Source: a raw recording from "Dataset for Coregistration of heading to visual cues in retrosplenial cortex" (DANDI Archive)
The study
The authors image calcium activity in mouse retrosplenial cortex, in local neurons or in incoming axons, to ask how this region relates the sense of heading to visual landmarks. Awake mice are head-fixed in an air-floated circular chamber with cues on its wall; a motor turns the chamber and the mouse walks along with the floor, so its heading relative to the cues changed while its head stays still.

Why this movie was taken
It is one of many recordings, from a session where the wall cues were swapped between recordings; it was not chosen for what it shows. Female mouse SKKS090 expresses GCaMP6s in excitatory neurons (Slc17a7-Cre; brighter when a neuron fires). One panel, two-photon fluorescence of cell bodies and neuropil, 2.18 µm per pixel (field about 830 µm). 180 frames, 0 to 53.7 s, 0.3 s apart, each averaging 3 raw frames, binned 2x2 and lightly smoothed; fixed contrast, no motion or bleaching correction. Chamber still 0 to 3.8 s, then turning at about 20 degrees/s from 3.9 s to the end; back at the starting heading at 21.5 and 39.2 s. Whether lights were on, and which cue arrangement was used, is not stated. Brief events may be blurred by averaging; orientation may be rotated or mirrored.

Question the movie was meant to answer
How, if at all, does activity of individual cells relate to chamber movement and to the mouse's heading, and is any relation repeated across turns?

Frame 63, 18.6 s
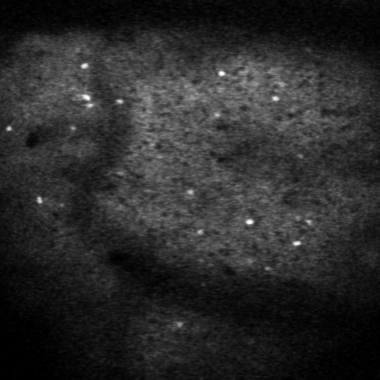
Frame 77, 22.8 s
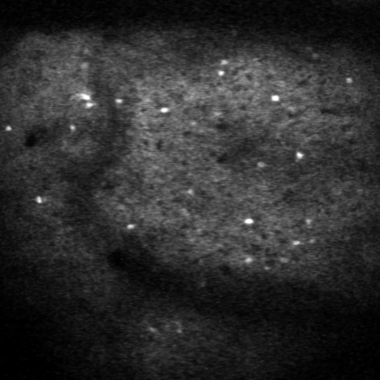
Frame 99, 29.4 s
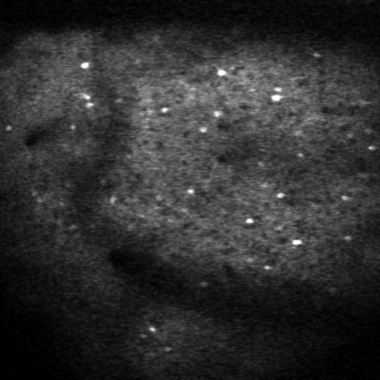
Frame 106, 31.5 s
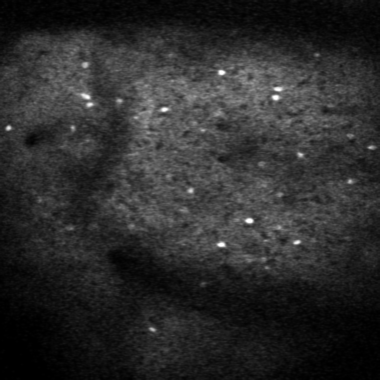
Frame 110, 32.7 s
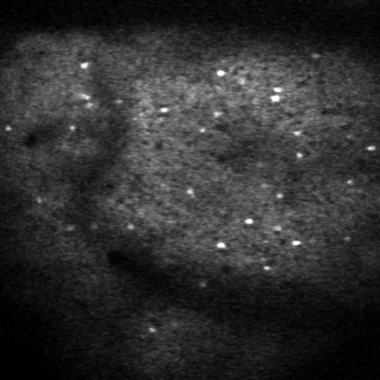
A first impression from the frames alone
One neuron starts within about 10° of the same heading on three turns, with a companion following. The lower-central cell steps up from background at 17.1, 34.2 and about 52.2 s (about 259 to 269°). The lower-right cell follows at roughly 270 to 285° each time. This is the best candidate in the movie for heading or landmark input. An extra burst near 41.4 s (about 48°) and long post-onset glow mean the cell is not driven by heading alone. The across-cell statistics in the summary are close to chance, so a selected cell may be a lucky match.

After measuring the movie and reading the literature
Several cortical neurons switch on at one heading
In a mouse held still inside a slowly turning arena, one neuron in the retrosplenial cortex brightened at nearly the same heading on all three turns, a second soon after it, and ten of 139 other bright spots repeated near that heading on two or three turns; what triggers them was not tested.

The cause cannot be tested in this clip: cue positions, lighting and running are unknown, only 2.8 turns are shown, and none of five other movies repeats the result.

What is seen is clear. With the head still and the chamber turning, the lower-central retrosplenial neuron reached half its rise at file headings of 54, 48 and 50 degrees on three turns. The lower-right cell followed 0.29 to 1.05 s later at 60, 69 and 59 degrees. Both are compact bodies. Drift was at most 1.1 pixels and the ring around each hardly changed. Averaging three raw frames limits timing to 0.3 s but cannot create steps in a cell a whole turn apart. Excerpting matters more: 540 of 7550 raw frames are shown, so three matches may not represent the session.

Was it a lucky choice? Among 141 active sites, the lower-central cell survives correction for the search (p=0.03); its companion alone does not (p=0.08). Same-cell repeats one turn apart number 22, against about 9 under two nulls. The excess persists on each pair of turns alone, at other thresholds, after thinning neighbouring sites, and after removing the shared signal.

The repeats are uneven. Four of 141 sites start at 45 to 70 degrees on all three turns, and twelve, including these four, repeat within 30 to 90 degrees on at least two; 106 never start there. That band holds 15 of the 22 repeats. At a looser threshold half of 42 repeats lie elsewhere, so the clustering is strong but not exclusive.

A cluster suggests something in the chamber, such as a wall cue, or an over-represented heading; this is inference. A shared bout of movement is the main rival: whole-field brightness is weakly lap-locked (p=0.029), yet moving all cells together matches the data in under 1% of alignments.

Several results count against a broad claim. Population similarity at one turn is no better than chance. A reliability test like the paper's finds 11 sites at p<0.05 where 7 are expected. The lower-central cell also fired at 187 degrees and its companion at 125. In an overlapping clip from the same mouse neither had an onset.

The source paper (PMC10082791) already reports such cells: 14.2% heading selective, an example repeating at one heading, a moderate excess near the cue, and landmark and alignment classes. So the observation is confirmed, position-locked drive is likely (about 70%), its cause is open, and the finding is ordinary. Following these cells through the cue swap with running recorded would decide.

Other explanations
1. Shared behavioural event (running, arousal) at about 17, 35 and 52 s, unrelated to heading. For: many cells start together at 52 s; whole-field brightness is weakly lap-locked (r=0.24, p=0.029). Against: 0.4-0.9% of joint alignments match; regressing out the shared signal leaves the excess. Running not recorded. About 15%.
2. Luck or selection. For: 141 ROIs, few turns, LR p=0.08 after correction, sector chosen after seeing the data. Against: LC p=0.03 corrected; the window test searches all sectors. About 10%.
3. Motion, focus or bleed-through. For: small ring bumps near onsets. Against: drift at most 1.1 px, somatic footprint, motion not lap-locked at p<0.05 (p=0.09). About 3%.
4. Slow rhythm near 17.5 s, which constant speed cannot separate from turns. Against: LC's 41-s burst. About 2%.
Within the 70%, a non-visual chamber-fixed stimulus (floor seam, odour, motor jolt) is not excluded.

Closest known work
Nearest: PMC10082791 (the source; opened). Same preparation and same result, neurons repeating at one heading as the chamber turns; it uses more turns and deconvolved spikes, and reports tiling with a moderate excess near the cue. Left as new: only that this clip's detectable repeats sit mostly in one sector, and the LC-then-LR order on 3 turns.
PMC10932540 (opened in part): tetrodes, 12% of mouse RSC units are head-direction cells following a cue; the head turns freely.
PMC7064342 (opened in part): head-fixed virtual reality; most task-engaged RSC neurons align to a landmark, with stronger responses during running; linear track.
PMC9761682, PMC6124005, PMC11399390 (not opened; search abstracts only): rat directional cells shaped by symmetry, landmarks or egocentric bearing.

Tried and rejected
- Population-vector autocorrelation: not above null at one turn (main p=0.70). Counts against a population-wide code in this clip.
- Whole-trace circular shift: not used, as it preserves between-lap intervals.
- rec_16005540: excess by lap rotation (41 pairs, about 26 expected) but not cell permutation (about 39 expected, p=0.34): shared timing, not cell identity. This shows that a shared event can mimic repeats.
- rec_16005552: best sector 8 pairs, 4.6 by rotation (p=0.023) but p=0.073 by permutation; total pairs not raised.
- LC and LR in rec_16005557: predicted near (259,217) and (368,207); registration clear at LC (r=0.53, next 0.24), weak near LR. No onsets; peaks 9 and 22 units. Nearby (207,239) is found at (266,225), so the plane is close. Cue change, depth and day cannot be separated.
- 180-deg partner for LC: the extra burst is 137 deg away; not supported.

